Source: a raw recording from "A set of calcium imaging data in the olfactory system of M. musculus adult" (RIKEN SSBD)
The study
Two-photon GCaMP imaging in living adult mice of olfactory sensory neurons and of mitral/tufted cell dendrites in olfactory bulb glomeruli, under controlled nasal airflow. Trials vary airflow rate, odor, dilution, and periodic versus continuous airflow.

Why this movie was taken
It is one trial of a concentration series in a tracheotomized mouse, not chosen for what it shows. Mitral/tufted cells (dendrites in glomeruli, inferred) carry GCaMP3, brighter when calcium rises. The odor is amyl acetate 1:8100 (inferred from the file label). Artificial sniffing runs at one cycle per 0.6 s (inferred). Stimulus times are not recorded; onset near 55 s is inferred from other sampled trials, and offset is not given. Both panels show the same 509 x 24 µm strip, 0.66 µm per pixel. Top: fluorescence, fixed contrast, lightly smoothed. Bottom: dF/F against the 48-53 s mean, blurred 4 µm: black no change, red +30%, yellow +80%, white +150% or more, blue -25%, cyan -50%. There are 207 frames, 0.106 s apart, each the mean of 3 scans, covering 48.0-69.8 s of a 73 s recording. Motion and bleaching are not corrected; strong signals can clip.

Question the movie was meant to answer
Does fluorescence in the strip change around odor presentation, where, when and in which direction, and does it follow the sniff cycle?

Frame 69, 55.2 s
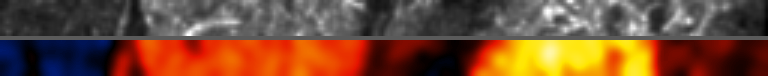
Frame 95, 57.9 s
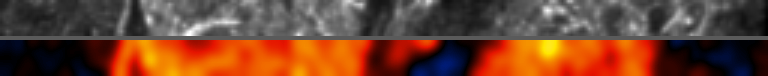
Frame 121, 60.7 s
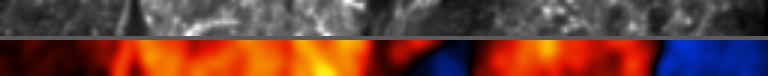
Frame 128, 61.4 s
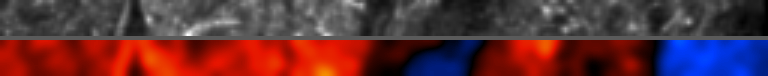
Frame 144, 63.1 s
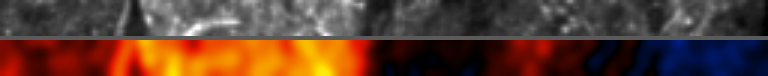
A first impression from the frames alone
Far-end suppression deepens while its excited neighbor weakens, then lifts within about a sniff. Seen: the far end is briefly lifted to about +20% early in the odor response, passes below its mean near 58 s and sinks to troughs near -21% at 61.4 s, then is near its mean by 61.7 s with shallower later troughs. Over the same seconds the adjacent glomerulus falls from about +45% to +15%. Inference: inhibition simply proportional to that neighbor should weaken, not deepen. Slowly accumulating inhibition, inhibition driven by the longer-lasting bright stretch or glomeruli outside the strip, or gradual loss of tonic airflow-driven input (for example receptor antagonism or adaptation) fit better. The bright stretch stays excited after the release, so it is not a sufficient source alone. Rapid recovery argues against bleaching, but reversible focal drift remains possible.

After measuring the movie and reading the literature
Odor response turns into suppression, then lifts
In one region of one living mouse's smell centre, in one trial, output-cell calcium first rose when an odor arrived, slid below its resting level over about six seconds, then climbed back at what is probably the end of the odor, half of the way within one sniff and the rest over another second or two.

Not testable here: replication, valve timing, axial motion against a structural marker, and mechanism. What follows concerns one region in one trial of one mouse.

The far end has a strong sniff rhythm before odor (period 0.5985 s, amplitude about 17%), so single frames mislead and I used sniff-phase-matched means. At odor onset the mean rises to +23%, crosses rest near 57.5 s and sinks to about -22% by 60.7-61.4 s, against a baseline cycle SD of 2.9%. All 21 of 21 tiles decline, end below -3 SD and rise in the first cycle after 61.45 s; 18 of 21 show the early lift. The neighbor's mean falls from +102 to +50% over the same cycles. The reader's decline and contrast are therefore real. The lift is slower than stated: about half in one cycle, the rest with tau near 1.2 s; the near-zero frame at 61.7 s is a sniff peak.

Could processing produce it? Undoing gamma or adding an offset changes depth (-18 to -23%) but not order. Lateral shift is at most 0.12 um, far-end structure and sharpness hold, nothing there clips. Recovery rules out bleaching as main cause.

The release coincides with changes in nearly the whole strip. I infer odor offset near 61.4 s.

The reader correctly noted that inhibition proportional to the neighbor should weaken; the neighbor alone gives R2 0.21. The alternatives omitted one: the region is first excited, so if excitation adapts under a held suppression, the sum slides negative without suppression growing. A never-excited dark patch gains most of its depth early, and a decaying patch plus that dark patch fits with R2 0.93. Three results count against leaning on this. Trained only during odor, that pair overshoots the release by about 0.11, although the strong neighbor plus dark patch predicts it (rms 0.037). The patches were chosen after the fact; 14 of 1431 tile pairs do as well. And models with slow or cancelling components fit equally well. I prefer it at 0.55, no more. Interglomerular inhibition and reduced tonic input are not separable; lower sniff amplitude fits either.

The nearest opened paper, PMC8059884, reports biphasic glutamate responses in 26 of 748 pairs and finds suppressed calcium nearly always with suppressed glutamate. PMC8578712 shows suppressive calcium responses removed by glutamate blockers. The record does not mention the event and the source paper was not found. What is left is timing detail and a phase advance of about 45 degrees that only partly returns: a clean example of a known kind.

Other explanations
1. Suppression that truly accumulates over seconds: fits equally well; the never-excited dark patch gains most depth early but does creep on to -16%. About 0.35.
2. Inhibition proportional to the strong neighbor, alone: disfavored; the far end falls while that neighbor halves, R2 0.21. About 0.05. A saturating relay is not excluded.
3. The bright stretch as sole source: disfavored; its cycle mean stays +65 to +88% through the release.
4. Loss of tonic or sniff-driven input (adaptation, receptor-level inhibition): compatible; sniff amplitude falls from 17 to 11% in the far end and from 12 to 3-5% in the dark patch. About 0.5 as the nature of the suppression, overlapping with readings above.
5. Focal drift: about 0.03. No lateral shift, stable structure and sharpness in the far end, opposite signs in different regions. Small axial motion not formally excluded. The left-end segment's sharpness rose from 0.20 to 0.29; excluding its border stripe, which became active, it stays 0.16-0.18, so this was not a focus change.
6. Bleaching: excluded as main cause by recovery to +3 to +5%.
7. Scatter from the neighbor making the early lift: confined to about x 648-663; beyond that the lift is about +25% without falling with distance. Out-of-focus neuropil not excluded.

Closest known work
Nearest opened: PMC8059884 (Moran et al. 2021), passages. Same: anesthetized, double-tracheotomized mice; glomerular mitral/tufted signals; adapting, suppressive and biphasic responses across inhalations. Biphasic glutamate responses in 26 of 748 glomerulus-odor pairs (3.5%), purely suppressive in 54 of 748 (7.2%); suppressed calcium nearly always came with suppressed glutamate. Left over here: the timing relative to a weakening neighbor and to a strip-wide release, and the phase advance, in one trial; neither was in the passages read.
PMC8578712, passages. Same: suppressive MT glomerular calcium responses, persisting under GABA-B block, abolished by APV+NBQX. Differs: aim and odor.
PMC6597857, passages. Same: odorant- and clean-air-linked suppression in mitral/tufted cells under artificial inhalation. Differs: single inhalation-triggered averages.
PMC7335155, passages. Same: notes inhibitory responses in sensory-neuron glomeruli. Differs: mainly mixtures, presynaptic.
PMC3610170, passages. Same: GCaMP2 mitral/tufted glomeruli. Differs: no matching suppression in passages read.
PMC6474342 (Economo et al. 2016): tried, not open; known only through citations in checks.

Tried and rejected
- Drift or focus change: no shift, stable far-end structure and sharpness; left-end sharpness rise traced to its border stripe.
- Bleaching: recovers. Clipping or repeated frames: none that matter.
- Scatter from the neighbor: no fall-off beyond the first columns.
- Display gamma or detector offset: changes depth, not order or sign. Each frame averages 3 scans (0.106 s), which resolves the 0.6 s sniff.
- Any one region as the sole template: R2 0.08-0.41.
- Mid patch plus dark patch as a predictive model: fails the held-out release.
- Separating growing suppression from fading excitation: not identifiable.
- Replication: no other movie listed. Economo et al.: not open. Last search refused for quota.

